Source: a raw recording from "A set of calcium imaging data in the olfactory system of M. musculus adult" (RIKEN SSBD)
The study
In vivo two-photon GCaMP imaging of sensory neuron cell bodies, their axon terminals in olfactory bulb glomeruli, and mitral/tufted cells, comparing activity during nasal airflow and during odors at several dilutions.

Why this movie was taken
It is one trial of a concentration series (octylamine and 'Pna' at several dilutions, plus blanks) in a living, tracheotomized adult mouse. Imaged: olfactory bulb mitral/tufted cells (dendrites in glomeruli, inferred) with GCaMP3, brighter when calcium rises. Odor: octylamine 1:8100, inferred from the file label. Artificial sniffing, one cycle per 0.6 s (inferred). Both panels show the same 509 x 24 µm strip, 0.66 µm per pixel. Top: fluorescence, gray, lightly smoothed. Bottom: dF/F against the mean of 48-53 s, 4 µm blur; black no change, red +30%, yellow +80%, white +150% or more, blue -25%, cyan -50%. 207 frames, 0.106 s apart, each the mean of 3 scans, from 48.0 to 69.8 s of a 73 s recording. Odor time is not recorded; onset near 55 s is inferred from other trials. No motion or bleaching correction, so drift can also change the color panel.

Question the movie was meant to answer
Does fluorescence in this strip change around the presumed odor time at this dilution, and if so where, when and in which direction?

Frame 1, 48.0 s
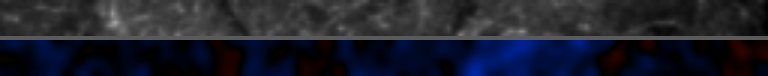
Mitral and tufted cells, the bulb's output neurons, send apical dendrites into glomeruli, where the tufts receive glutamate from sensory axons that share one odorant receptor. Periglomerular and short-axon cells shape that input, and granule cells inhibit the output cells deeper in the bulb. Spikes and synaptic input bring calcium into the dendrites, and GCaMP3 brightens as it binds that calcium. Airflow alone can drive some sensory neurons, so each artificial sniff may pace the output cells even without odor. The trial asks whether dilute octylamine adds to this rhythm, suppresses it or leaves it unchanged.

The odor is presumably still absent, and the dendritic neuropil shows resting fluorescence, with fine bright processes and darker gaps that may be vessels or borders between glomeruli. One domain about 80 µm long, beside such a gap, sits roughly 10% below its own 48–53 s mean, while most other neuropil is only 2–3% below. That length fits a single glomerulus, so its tufts are probably between bouts of calcium entry, either in a trough of the sniff cycle or in a slower spontaneous lull. The domain must therefore be brighter at other times in the baseline. This is not evidence of odor inhibition, and one frame cannot exclude tissue movement.

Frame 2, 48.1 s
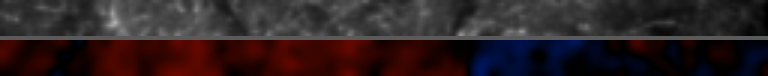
Calcium probably rises together in mitral/tufted dendrites across several glomeruli, as a synchronous burst of input would cause. Within one 0.1 s step, more than 200 µm of neuropil on one side of the dark gap goes from just below its mean to roughly 7–9% above it. The low domain across the gap gains about half as much and stays some 4% below its own mean, while neuropil farther along that side changes little.

Air-driven sensory input at the start of a sniff could produce so fast and broad a rise, with no odor needed. The unequal gains on the two sides of the gap suit glomeruli that differ in how strongly airflow drives them. The low domain seems to share the upswing but ride on a slower lull, so a sniff trough alone no longer explains its deficit well. The fine bright processes hold their positions, which argues against sideways drift, though one step cannot exclude a small shift in depth. Repetition every 0.6 s would favor sniff coupling.

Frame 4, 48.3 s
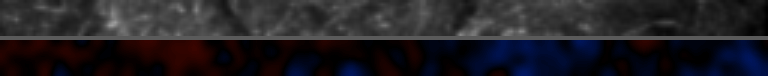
The mitral/tufted tufts begin to lose calcium about 0.1 s after their brief peak, as expected once one sniff's input ends. The glomerulus-sized domain beside the brightest process stands about 11% above its mean at 48.2 s and only 3% above at 48.3 s, while the longer stretch between it and the gap slips from about 7% back to its mean.

GCaMP3 signals take roughly a fifth to a quarter of a second to decay in beating heart cells (PMC4630588). A fall of 8% of total fluorescence in one step is therefore brisk but possible, provided these tufts also carry a standing calcium signal. Tissue movement fits less well: the processes shift sideways by well under a micrometre, and the change is large in some glomeruli and slight in others. A small change in depth cannot be strictly excluded.

The domain across the gap stays about 4% low and barely changes, so its slower lull outlasts this sniff-scale flicker.

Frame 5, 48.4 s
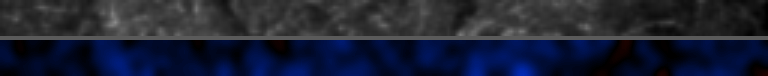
The dendritic tufts on both sides of the gap reach the low point of their cycle together, probably because calcium entry has paused between sniffs. Most of the strip now sits roughly 3–7% below its mean. The glomerulus beside the brightest process makes the largest swing, from about 11% above its mean at 48.2 s to 5% below. Its tufts are therefore probably the most strongly driven by airflow, and a sniff-paced swing around a mean must spend part of each cycle below it.

The domain across the gap was already low and changes much less, so the strip is not simply dimming by one common factor, as it would if the whole tissue moved out of focus together.

From peak at 48.1–48.2 s to this trough takes about 0.2–0.3 s, close to half a 0.6 s sniff cycle. If artificial sniffs drive it, another peak should come near 48.7–48.8 s in the same glomeruli and in the same proportions.

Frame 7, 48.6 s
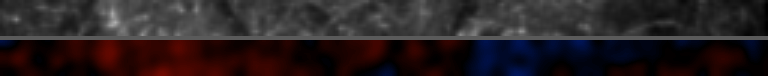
Mitral/tufted tufts on one side of the gap brighten together again, so the glomeruli are now following a repeated drive, most likely the next artificial sniff. The neuropil stays low through 48.5 s, then the same broad stretch climbs to roughly 3–7% above its mean by 48.6 s. The excess is again strongest in the glomerulus-sized domain beside the brightest process, so each glomerulus keeps its own share of the drive.

This upswing follows the first by about 0.5 s, within one frame of a 0.6 s sniff. Anesthetized rodents breathe at about 2–4 Hz (PMC7378796), and through a tracheal opening that air bypasses the nose, so breathing could pace tissue movement but not nasal input. One repeat cannot fix the period exactly, but the recurring pattern favors air-driven glutamate release. In other anesthetized mice, many tufted cells and some mitral cells show calcium signals locked to nasal airflow without odor (PMC7378796).

The domain across the gap recovers only slightly and stays below its mean. Its slower lull persists, and the shared drive affects it less.

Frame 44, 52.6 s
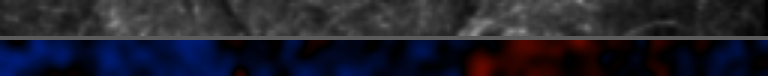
The glomerular domain across the gap has come out of its slow lull, so its mitral/tufted tufts probably hold more calcium than four seconds ago, before the presumed odor. It was 4–9% below its mean in the earlier frames; now it dips only about 4% below at 52.1 s, then sits roughly 5–7% above from 52.3 to 52.6 s, with its brightest part near 14%. The opposite end of the strip has shifted the other way, staying below its mean throughout this cycle.

Opposite shifts could reflect independent spontaneous activity in separate glomeruli, but a slow tilt or depth drift would also do this, even with the processes holding their sideways positions.

The fast rhythm persists, with a trough at 52.0–52.1 s and a peak at 52.3–52.4 s, and over the intervening seconds it has kept a 0.6 s period, as artificial sniffs would impose. Across these cycles its swing in the domain across the gap is about half that of its neighbours or less, and it changes at glomerular borders, which favors glomerulus-specific airflow drive over movement of the whole strip. An odor response must exceed both this rhythm and the slow wandering.

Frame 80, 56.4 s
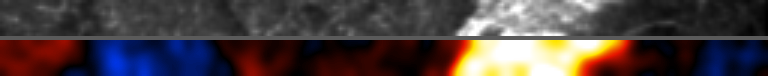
The mitral/tufted tufts of the glomerulus across the gap now carry a large, sustained calcium load, most likely because octylamine is driving the sensory axons that converge there. This domain, about 100 µm long, switches on at 55.1–55.2 s and averages some 85% above baseline within 0.2 s. It then stays roughly 100% to over 150% above it, where the display saturates, far beyond the earlier rhythm and slow wandering. Its edge follows the gap and the processes hold their positions, so drift cannot easily explain it.

The response still pulses: it is strongest at 55.8–56.0 s, sags at 56.1–56.3 s and recovers by 56.4 s, as sniff-paced input would do. It peaks about 0.1 s before its neighbours, so odor has moved this glomerulus earlier in the sniff.

At the same moment the glomerulus beside the brightest process loses calcium. It falls to its usual trough near 55 s but fails to recover, averaging about 12% below its mean over the first sniff, and later peaks reach only about -3%. A blank trial shows no such drop. Reduced sensory input or inhibition by local interneurons could do this; in other work, suppressed mitral/tufted calcium usually went with reduced glutamate input, which favors the former (PMC8059884). The stretch between this glomerulus and the responder instead pulses higher, to about 24% at 56.6 s, and the far end of the strip begins a weak rise.

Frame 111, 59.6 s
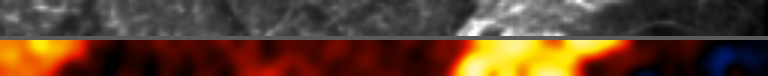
A second glomerulus has joined the response, so octylamine probably drives at least two receptor channels here, with different delays. At the end of the strip farthest from the first responder, a sharply bounded domain about 55 µm long climbs sniff by sniff from roughly 15–20% above its mean at 56.4 s to about 40–80%, and stays there through the whole cycle. Its bright processes brighten in place, favoring calcium entry over drift. The delay could reflect weaker receptor affinity or slow network recruitment.

The first glomerulus remains strongly active but has sagged to an average of roughly 70–100%. Sensory adaptation or feedback inhibition could cause this; bleaching is unlikely, since its neighbours have not dimmed.

Both responders pulse, but the late one bottoms near 59.4 s, about two frames after the first, so each receives separately timed input within the sniff. The suppressed glomerulus beside the brightest process has climbed back gradually, from about 12% below its mean just after odor onset to near baseline by 59 s, and its sniff pulses have returned. It recovers while the first responder is still active, so the suppression was transient: its cause has adapted or been overtaken by excitation.

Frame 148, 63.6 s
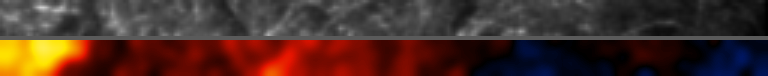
The first responder's mitral/tufted tufts have shed their odor-evoked calcium, probably because octylamine left their receptors about six seconds after it arrived. This glomerulus takes its last full pulse near 61.3 s, then falls with a half-time of about 0.3 s to baseline by 62.2 s, and in this cycle lies within about 7% of it on average.

The whole strip registers the change. At 61.1–61.3 s the glomerulus beside the brightest process jumps from near baseline to about 25%, the stretch between it and the gap rises too, and the quiet neuropil beyond the first responder flickers up about 9%. A blank trial shows no jump then, so it looks like an off-response. Release from suppression or a change of input at odor offset could cause it; some interneurons around glomeruli fire at odor offset (PMC3578271). Both glomerular domains still swing with each sniff, to about 24% and 34% at 63.1–63.2 s.

The late responder reached about 85% near 62 s and is now just past its peak, averaging 70–75% with spots near 110%. It still pulses by about 10 points per sniff, later than its neighbours. GCaMP3 decay alone should not last this long, so calcium is still entering. Its sniff locking suggests lingering odorant or prolonged sensory input more than purely self-sustaining tufts.

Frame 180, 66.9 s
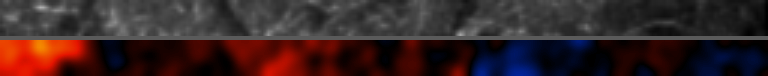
The late responder's mitral/tufted tufts are losing their sustained drive but still receive a pulse of input with each sniff. This glomerulus, averaging 70–75% above its mean at 63.6 s, falls from about 50% to 25% between 66.3 and 66.7 s, then climbs back to roughly 33% by 66.9 s. The first responder lost its signal with a half-time of about 0.3 s, and at such a rate this one would largely vanish within a second or two, so calcium must still be entering. Lingering odorant could supply it sniff by sniff; waning tuft excitation could add to it.

The neuropil beside the gap has eased to about 3–16%, with its trough at 66.4–66.5 s and peak at 66.7–66.8 s. The late responder bottoms as its neighbours peak, so shared motion alone cannot explain its pulse.

The first responder now sits roughly 5% below its mean, with its lowest spots near -14%. After-inhibition is possible, but its baseline lull was as deep, and drift remains an alternative.

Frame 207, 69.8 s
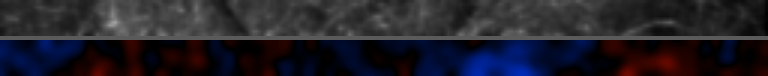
The late responder's mitral/tufted tufts have shed their extra calcium, so the drive that outlasted the first response has ended or become too weak to detect. This glomerulus, about 33% above its mean at 66.9 s, steps down with each sniff to near baseline by 68.5–69 s and then stays within about 6% of it on average. Lingering odorant may have cleared, or self-sustaining tuft excitation may have died out; its reversal argues against lasting drift or damage as the source of the earlier signal.

The neuropil beside the gap has also lost its excess. It still dips about 10% at 69.4–69.6 s and recovers by 69.8 s, so the airflow-paced rhythm outlives the odor response.

The first responder remains about 7% below its mean, about 20% at its lowest spot, and pulses only weakly, as it did before odor. Prolonged after-inhibition is possible, but its baseline lull was nearly as deep. Farther along, a weak excess traces a curved process, suggesting slight displacement or refocusing more than tuft activity.

Overall, two glomeruli showed clear, reversible, staggered increases, and a third was briefly suppressed at odor onset; this late dip in the first responder is not evidence of inhibition.

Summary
Olfactory sensory axons release glutamate onto mitral/tufted tufts in glomeruli. Calcium then enters the tufts and GCaMP3 brightens, while local interneurons shape the response. From 48 to about 55 s the neuropil pulsed every 0.60 s by up to about 8% either way and wandered more slowly. The pulse size changes at glomerular borders and the tissue moves sideways by less than 0.1 µm with each cycle, so airflow-driven activity explains the rhythm better than movement. Small depth changes and slow drift cannot be fully excluded.

At about 55.2 s one glomerulus beside the dark gap switched on within a few frames. It averaged about 140% around 55.8–56.6 s, with parts beyond the display limit, and pulsed once per sniff. It sagged, probably through adaptation or feedback inhibition, then fell from about 61.3 s to baseline by 62.2 s. The glomerulus beside the brightest process dropped about 12% below its mean over the first odor sniff and recovered over some four seconds.

A second glomerulus at the far end began a weak rise near 56 s and climbed sniff by sniff to about 85% near 62 s, after the odor had probably ended. It was near baseline by 68.5–69 s. At about 61.2 s the neuropil between the responders stepped up, stayed raised for several seconds and recovered. The fast rhythm continued afterwards.

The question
Yes: fluorescence changes in both directions. The first responder rises abruptly at about 55.2 s, and the second climbs from about 56 s at the opposite end. Both far exceed the baseline wandering and have sharp, glomerulus-like borders. The glomerulus beside the brightest process decreases from about 55.1 s. That drop is small, but it is larger than any comparable baseline step and recurs in octylamine 1:900 and both 'Pna' trials, while the blank shows none.

The rise at about 61.2 s is also absent from the blank and recurs in that glomerulus in all the odor trials, about six seconds after onset, so it probably marks odor offset. The blank has only weak wandering, up to about 19% at the far end. An odor cause is therefore well supported, though odor time is unrecorded. 'Pna' drives the same two responders, so they are not selective for octylamine. The late dip beside the gap at 69.8 s resembles that at 48.0 s and does not demonstrate inhibition.

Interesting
1. The late glomerulus outlasts the early one by several seconds and keeps pulsing with each sniff. Lingering odorant, prolonged sensory input or self-sustaining tuft excitation could explain this. In other work, glutamate input to these cells can itself build slowly or outlast odor (PMC8059884). I am confident of the timing but unsure of the cause. Imaging sensory terminals alongside the tufts, with measured odor delivery, would separate input from network persistence.

2. During odor the two responders shift in opposite directions within the sniff: the first peaks about 0.1 s earlier than before odor and the second almost 0.2 s later, while the glomeruli between them barely shift. The octylamine 1:900 trial shows the same, the 'Pna' trials less. Timing within the sniff could therefore carry odor information. I am moderately confident. Recording the sniff pump and changing its rate would test it.

3. The glomerulus suppressed at odor onset jumps to about 25% at presumed offset. Odorant could first reduce its sensory input, by blocking airflow or odor responses at the receptor or by presynaptic inhibition, and then release it; lateral inhibition between glomeruli is an alternative. I am confident of the decrease but not of its cause. Imaging its sensory terminals, then blocking GABA receptors, would test it.

